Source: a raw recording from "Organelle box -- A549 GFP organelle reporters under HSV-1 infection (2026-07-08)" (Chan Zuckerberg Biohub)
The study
Live A549 human lung adenocarcinoma cells, each well carrying one GFP organelle marker, are imaged uninfected or infected with mCherry-tagged herpes simplex virus 1 (MOI 3). The collection pairs organelle, label-free, nuclear and virus images of the same fields over time. For this marker there are 18 uninfected and 32 infected fields.

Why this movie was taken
It is one of the uninfected control fields. Four panels show one field: top left, GFP-tagged TOMM70 (mitochondrial outer membrane), a maximum projection that may not span the whole cell depth; top right, phase reconstructed from brightfield, one plane; bottom left, the virus's mCherry channel, one plane, no virus having been added here; bottom right, Hoechst (DNA), one plane. Seven frames, at 0, 3, 6, 9, 12, 15 and 18 h after virus was added to the infected wells; 0.351 µm per pixel; spinning-disk confocal. Fluorescence is reduced in size, with gamma 0.7 and fixed contrast, so the brightest parts can saturate. Bleaching, drift and focus are uncorrected. Cells can move, divide or detach unseen between frames. Fields of one well may overlap and are not independent replicates. The field was not chosen for any event.

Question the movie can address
What do the mitochondria, nuclei and cell layer of uninfected cells look like over 18 h, as a baseline for the infected wells?

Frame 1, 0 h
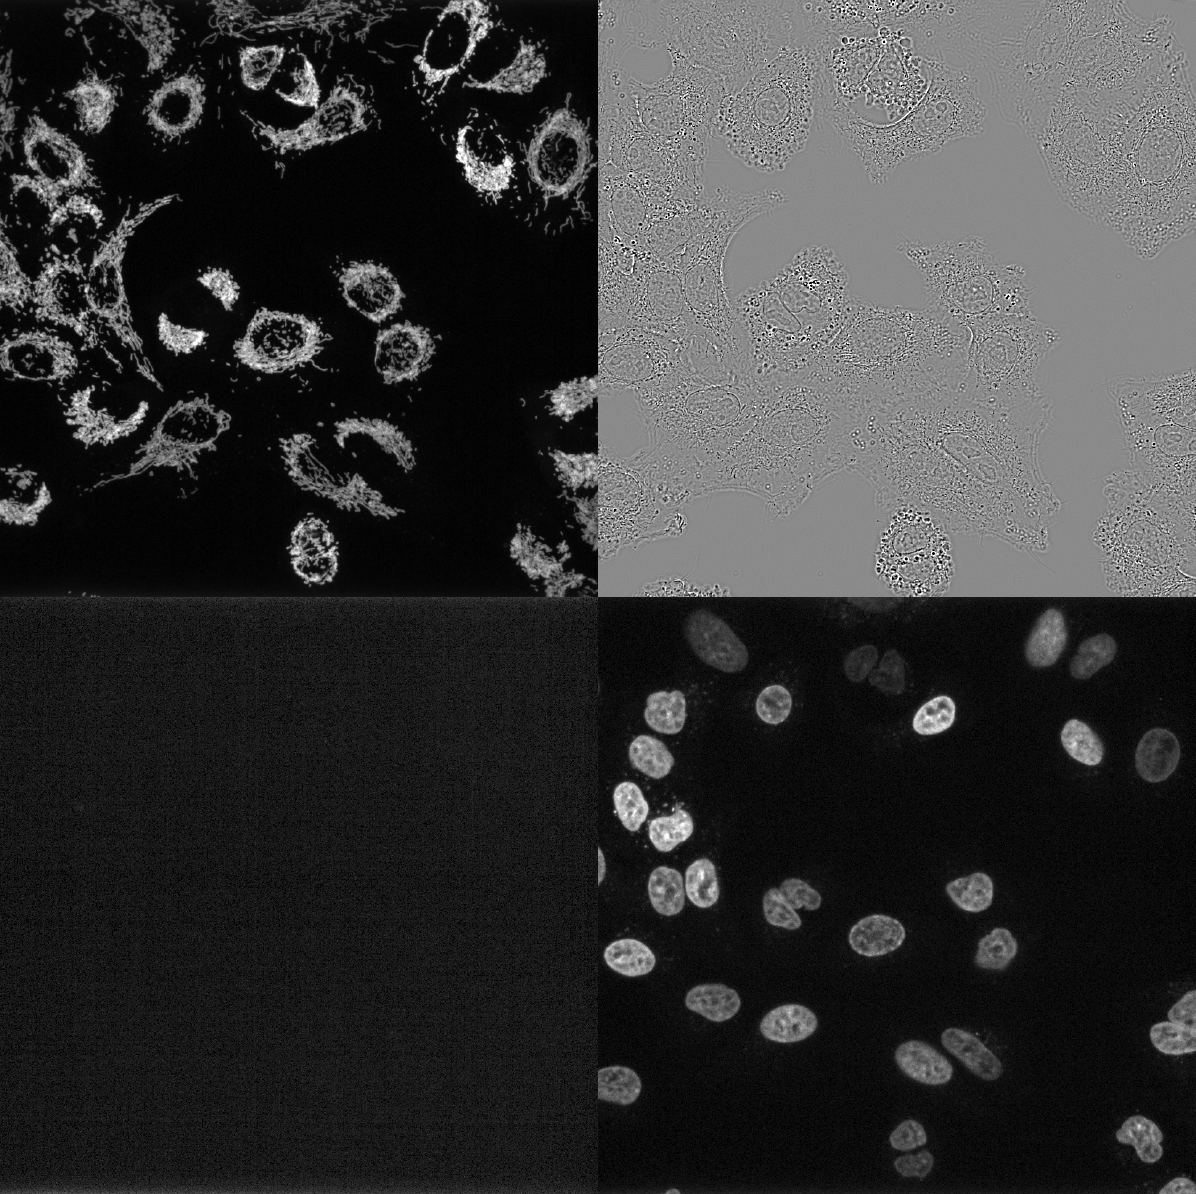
A549 cells, a line derived from alveolar epithelial cancer, grow here as a loose sheet with open gaps, so they have room to spread, crawl and divide. TOMM70 is an import receptor on the mitochondrial outer membrane, so its GFP tag outlines the network. In other cells, fusion, fission and transport along microtubules continually reshape such networks. HSV-1 is known from other work to disturb mitochondrial distribution, chromatin and cell adhesion; this well received no virus and shows how much these features vary on their own.

At 0 h the cells look mostly healthy and attached. Spread cells carry thread-like mitochondria, packed around the nucleus and thinning toward the edges. Others gather them into a crescent on one side of the nucleus. The compact, granule-filled cell near the bottom has a tighter, coarser network, and the granules are possibly lipid droplets or vacuoles. Nuclei are smooth ovals or lobed, with textured chromatin and no condensed mitotic figure. Several lie in close pairs, and around two pairs the mitochondria form crescents on the outer sides. These could be daughters of a recent division or binucleate cells; one frame cannot tell. The mCherry channel shows only background, as expected without virus.

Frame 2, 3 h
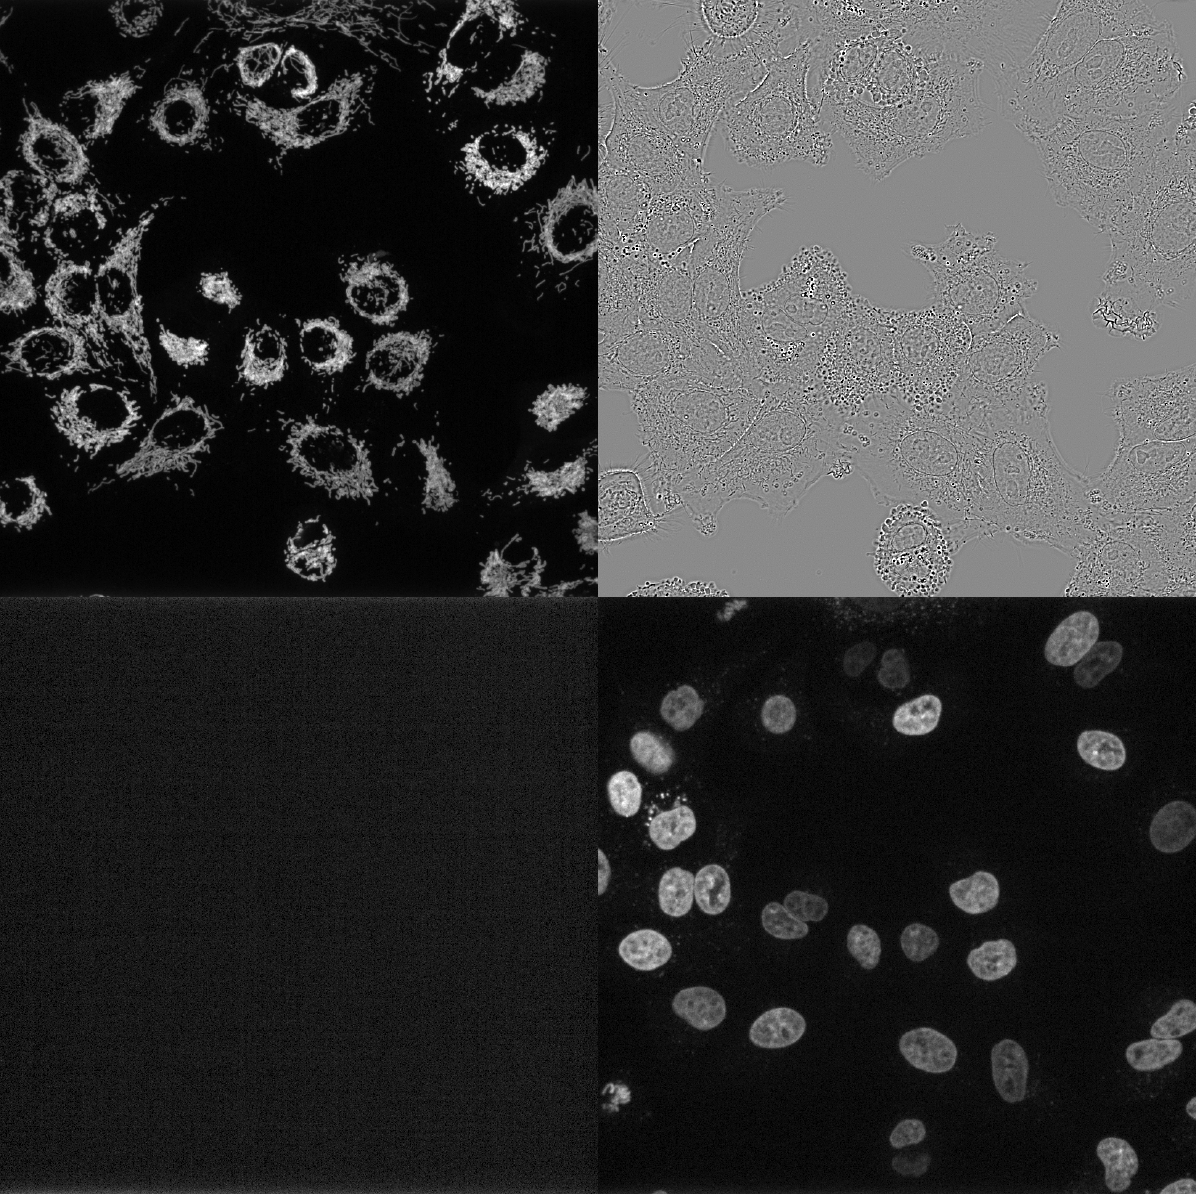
Uninfected cells are cycling: between 0 and 3 h the central cell with one large oval nucleus was replaced by two neighbours with smaller nuclei, each with its own mitochondrial ring. It most likely divided, sharing its mitochondria between the daughters; mitosis itself fell between frames. Two other cells, at the top and lower-left edges, now have clumped chromatin and sharp, rounded outlines, consistent with early mitosis. Their mitochondria lie around the chromosomes, as expected when the organelles are kept clear of the spindle.

Of the close pairs noted earlier, the lower one has moved apart, and its outer crescents have become a ring around one nucleus and a compact cluster beside the other. That favours two separate cells, perhaps sisters, over one binucleate cell. The central pair stays together with outer crescents, so it remains unresolved. Elsewhere networks shift around nuclei but stay thread-like, without general fragmentation, and mCherry stays at background.

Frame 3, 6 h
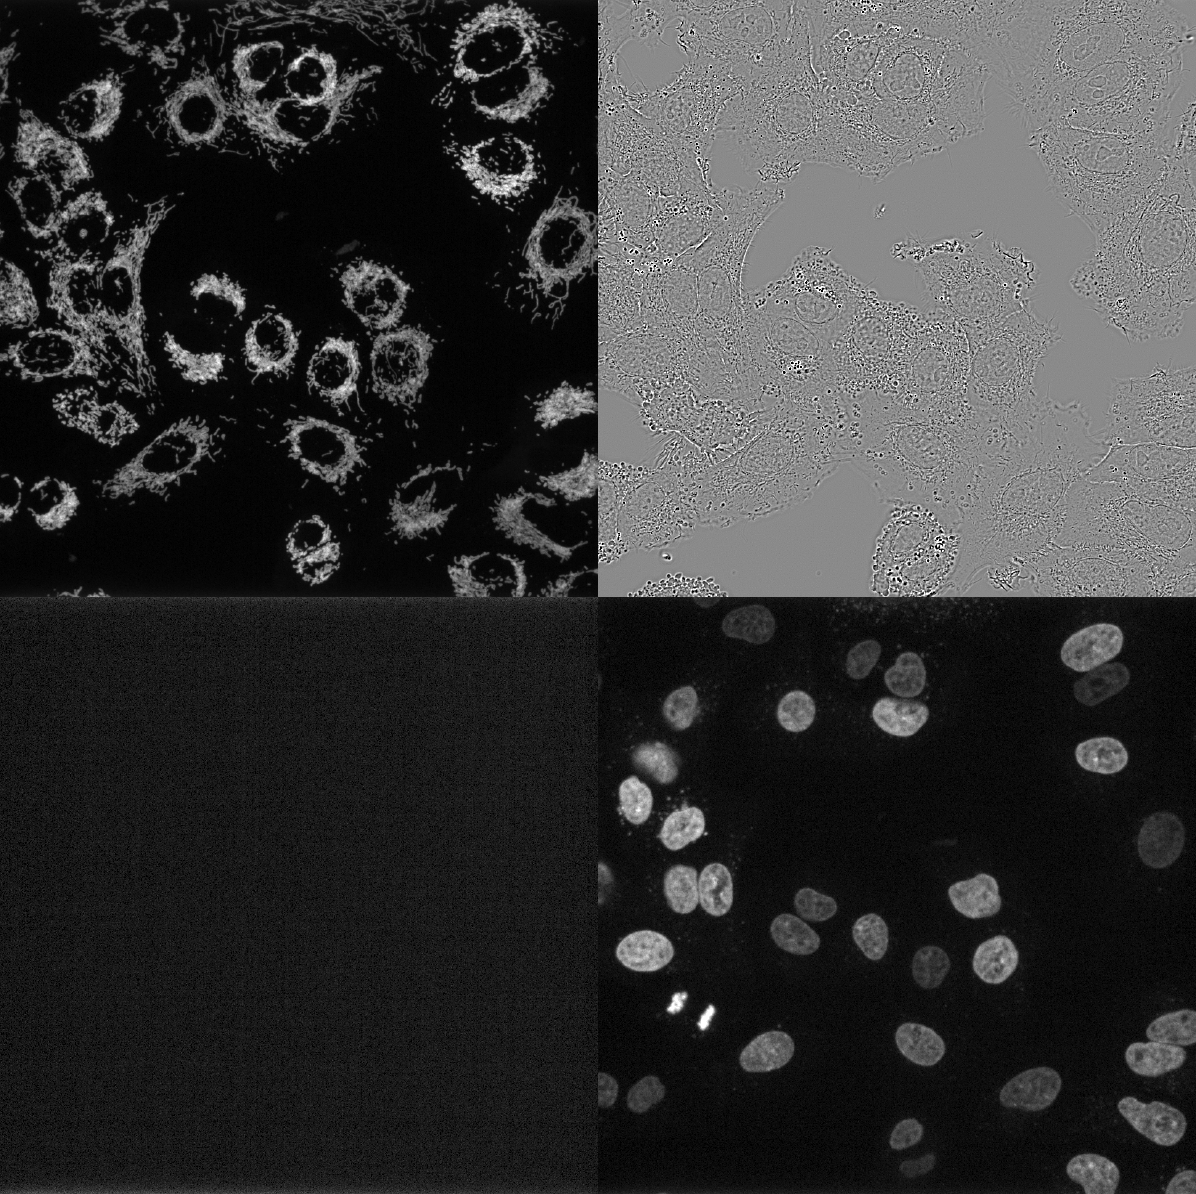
Uninfected cells keep dividing, and here one is caught separating its chromosomes. The cell at lower left that had a textured interphase nucleus at 3 h now holds two compact, parallel chromatin masses, consistent with late anaphase or telophase. Its ring of mitochondria has become short pieces and beads distributed around both sets, probably because mitotic kinases activate the fission protein DRP1, as shown in other cells [PMC8595210]; this would help share mitochondria between daughters. Neighbouring interphase cells keep thread-like networks, so the change is local to this cell.

The mitotic candidate at the lower-left edge has been replaced by two small smooth nuclei, each with its own mitochondria, supporting a completed division. The one at the top edge has also left mitosis: a faint smooth nucleus lies there, and a second, mostly cut off by the edge, could be its sister. The earlier central daughters have moved apart, and cells at lower right have spread into open space. The central pair has separated slightly yet keeps its outer crescents, so it stays unresolved. mCherry remains at background.

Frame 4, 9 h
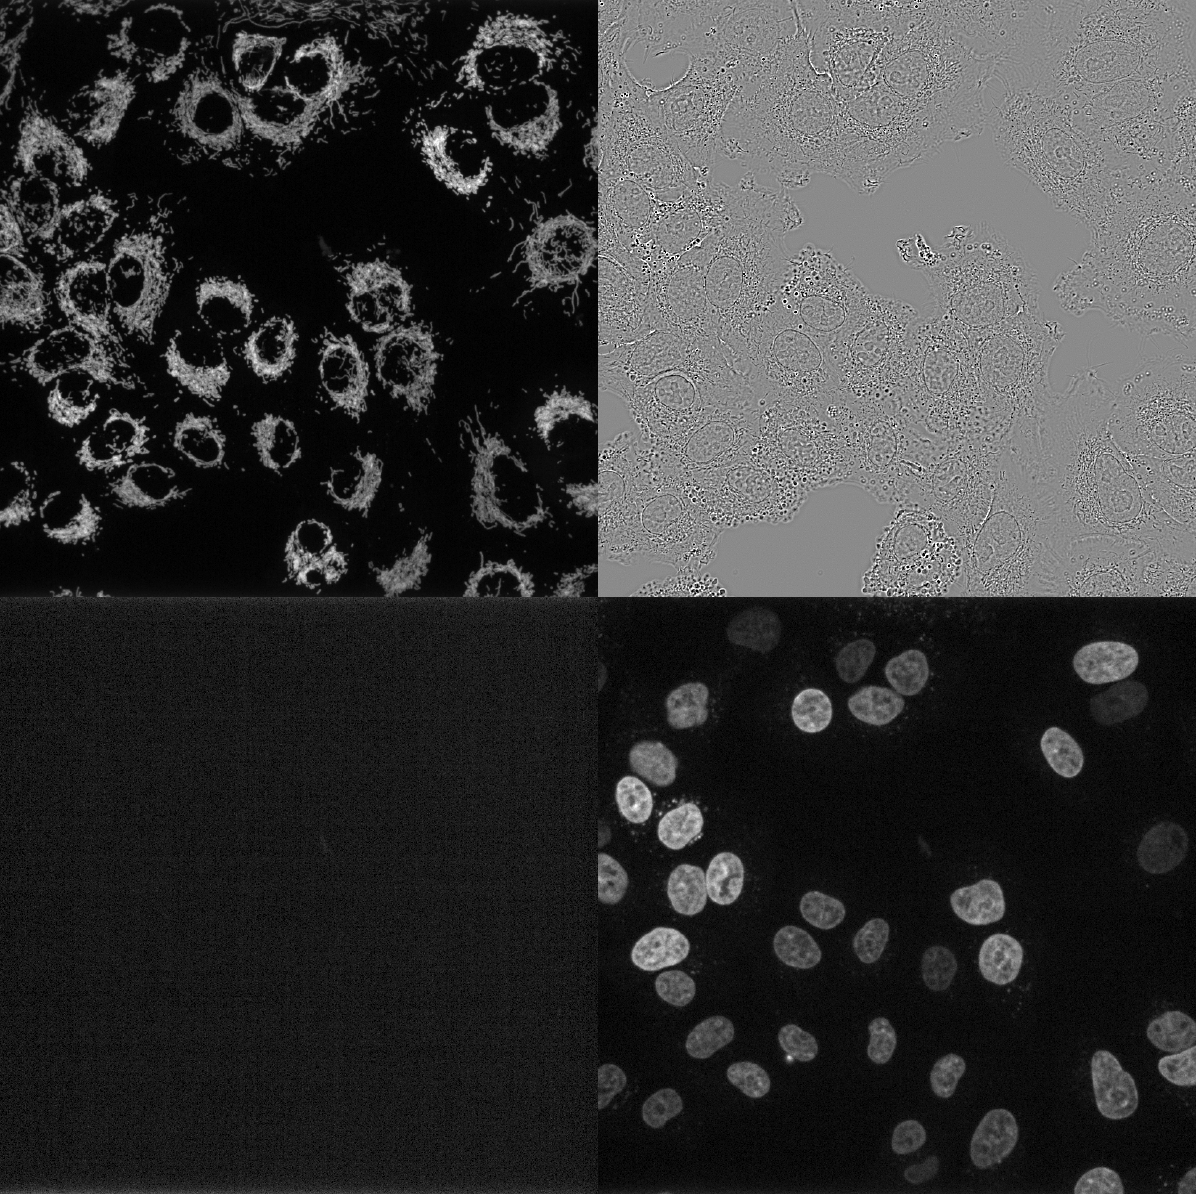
Uninfected cells keep proliferating, and the 6 h anaphase cell has finished dividing. Its two chromatin masses are now separate, smooth interphase nuclei, each surrounded by its own mitochondria. The beads and short pieces have given way to longer threads, although one daughter's network is still coarse. Fusion has probably outpaced fission again as mitotic kinase activity fell, so fragmentation in this control is brief and tied to division.

Two neighbours, each with one large oval nucleus at 6 h, appear to have been replaced by pairs of smaller nuclei with compact mitochondrial rings or crescents. Both probably divided between frames. A tiny DNA-positive spot beside one daughter could be a micronucleus or debris.

The cell bordering the central gap has drawn its long mitochondrial tail into a compact perinuclear mass as the sheet advances into the gap, suggesting that network shape follows cell shape. The central pair has separated a little further, favouring two cells without proving it. A faint mCherry streak also appears in the other fluorescence channels, so it is probably debris, not virus.

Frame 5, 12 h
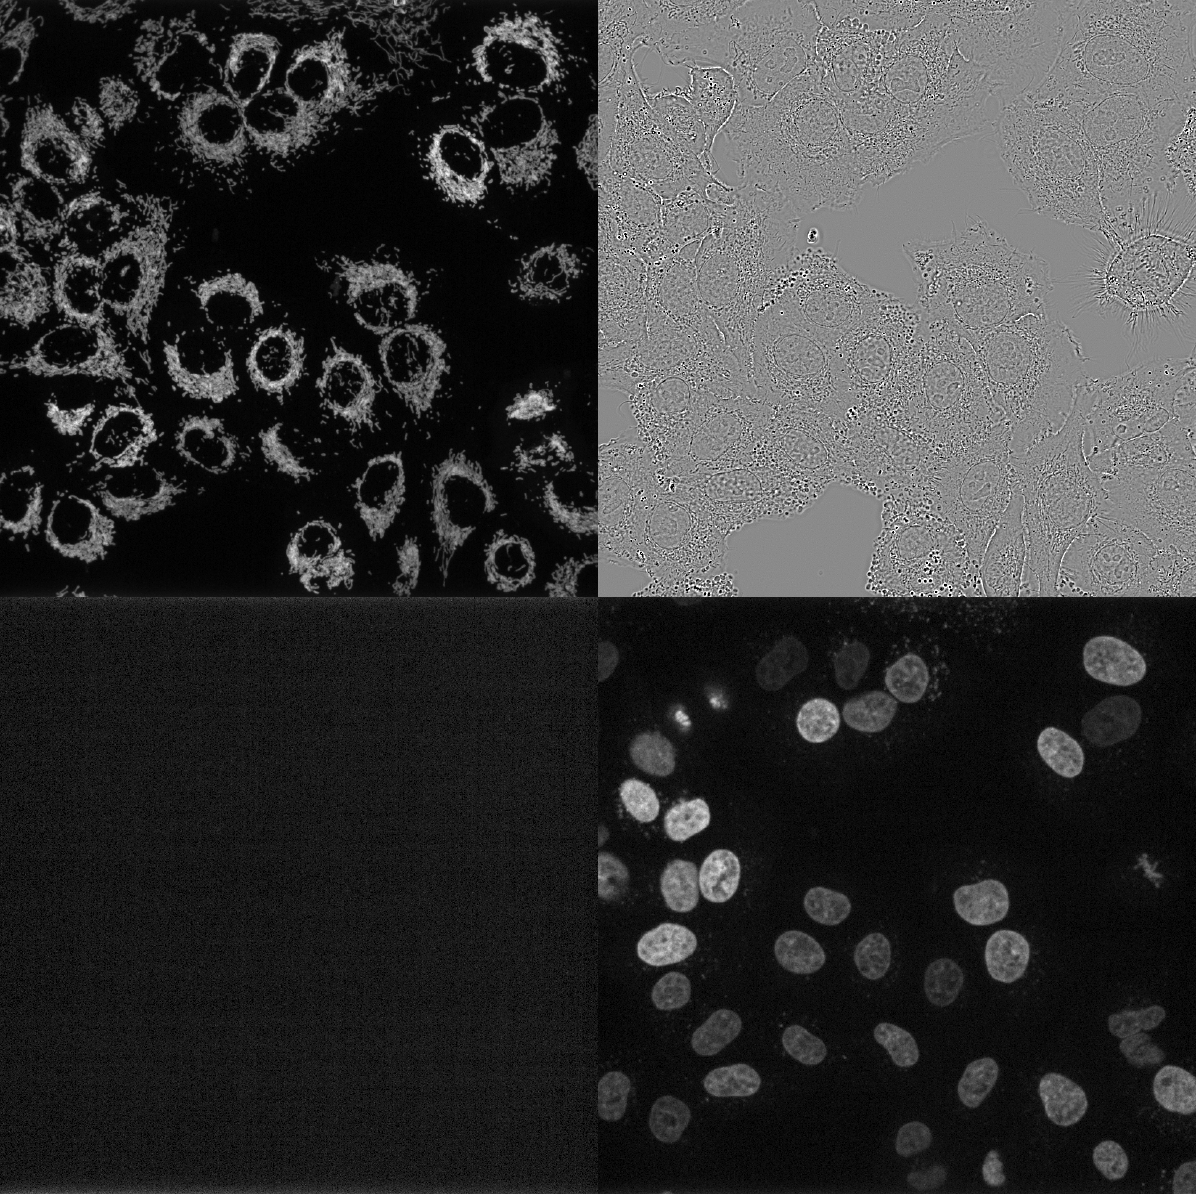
Division continues in the uninfected cells, with two at different mitotic stages. The broad cell bordering the gap near the right edge has rounded up, leaving radial fibres attached to the substrate, and its oval nucleus has become an irregular cluster of condensed chromosomes, consistent with prometaphase. Its long radiating mitochondria have been drawn in and are mostly shorter pieces, with a few threads left. Its summed TOMM70 signal is only about 40% of that at 9 h, probably because the taller cell now extends beyond the imaged depth, so the network looks sparser than it is. The fibres probably preserve adhesion and guide respreading, as in other cells [PMC7614879]. At upper left, another cell's nucleus has become two compact chromatin masses, each beside its own small mitochondrial cluster, consistent with telophase and shared inheritance.

Near the right edge, two small, faint nuclei with separate mitochondrial clusters have probably replaced one nucleus through division. Interphase cells elsewhere remain broadly thread-like, and the central pair keeps its outer crescents. The tiny DNA-positive spot is gone and could be debris or a micronucleus now out of plane. The streak has left the mCherry plane. Rounding, retraction and mitochondrial shortening therefore occur without HSV-1.

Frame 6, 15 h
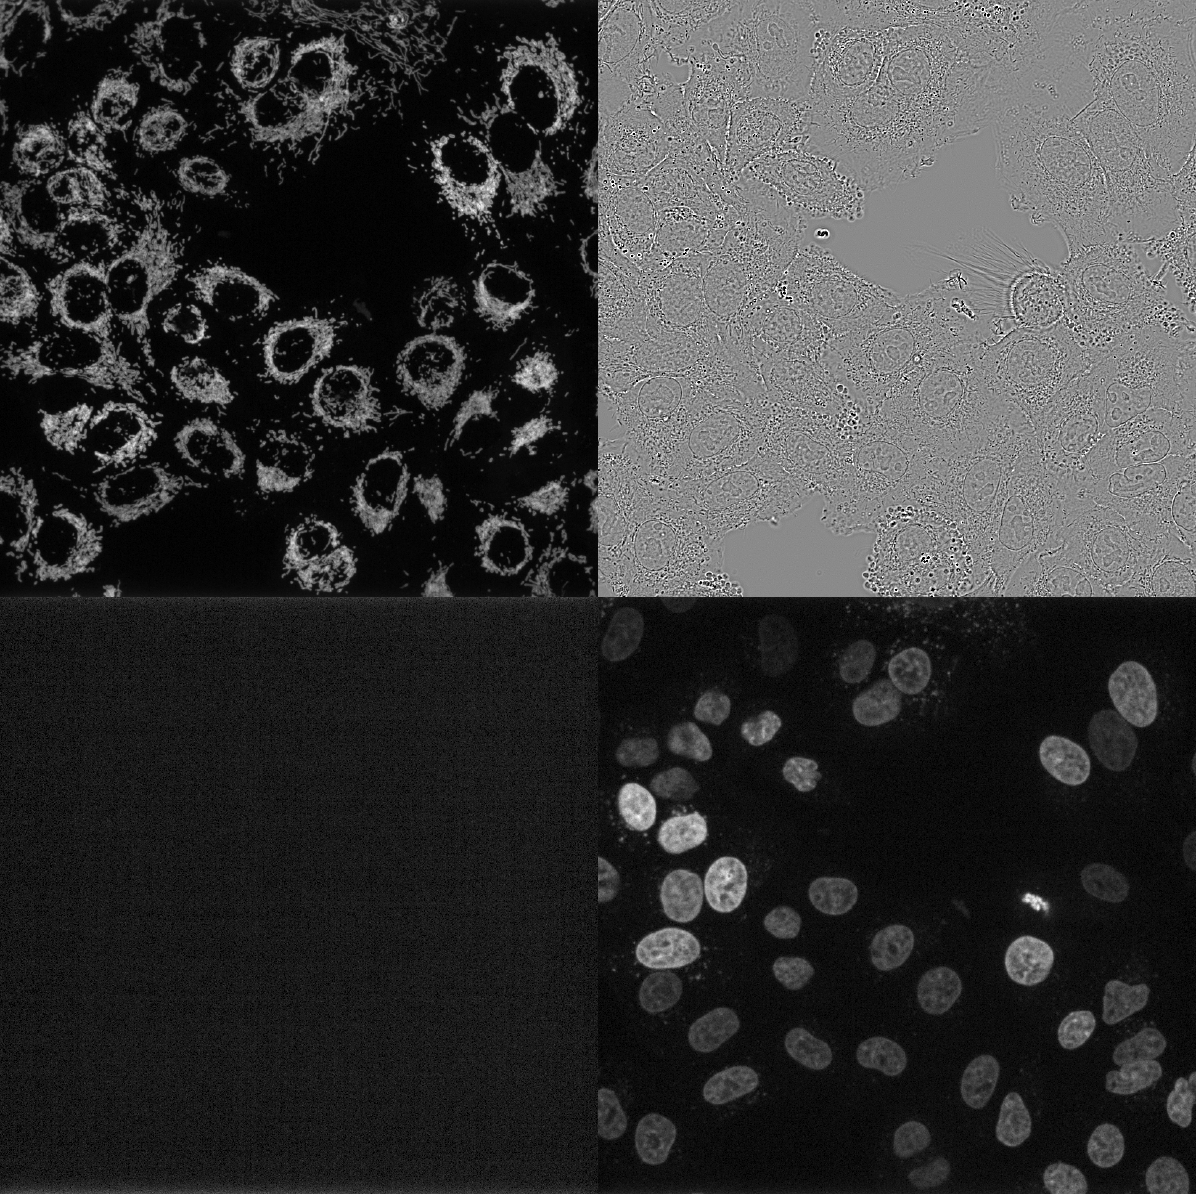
Asynchronous division in the uninfected cells now resolves the central pair. Its lower nucleus has been replaced by two smaller ones, each with a compact mitochondrial ring or cluster, while its partner stays in interphase. Nuclei sharing cytoplasm usually enter mitosis together, so these were most likely two separate cells.

Another gap-bordering cell has rounded up. Its chromosomes form a compact, irregular bar, consistent with late prometaphase or metaphase, and retraction fibres mark the ground it has just vacated. Its dense network now appears as a loose shell of short threads and pieces, whereas its interphase neighbour is unchanged. The shell carries only about a third of the cell's earlier TOMM70 signal, so much of the network probably lies beyond the imaged depth.

The 12 h prometaphase cell has exited mitosis: a smooth nucleus now has a mitochondrial ring, with a possible sister at the edge. At upper left, the telophase cell's two nuclei have re-expanded, and the neighbour below it appears to have divided too, leaving two nuclei with compact mitochondrial rings. Beside this cluster, one round nucleus has probably yielded two daughters whose clumped chromatin suggests early G1. Both gaps have narrowed, leaving about 8% of the field bare, as proliferation and spreading fill the sheet; mCherry remains at background.

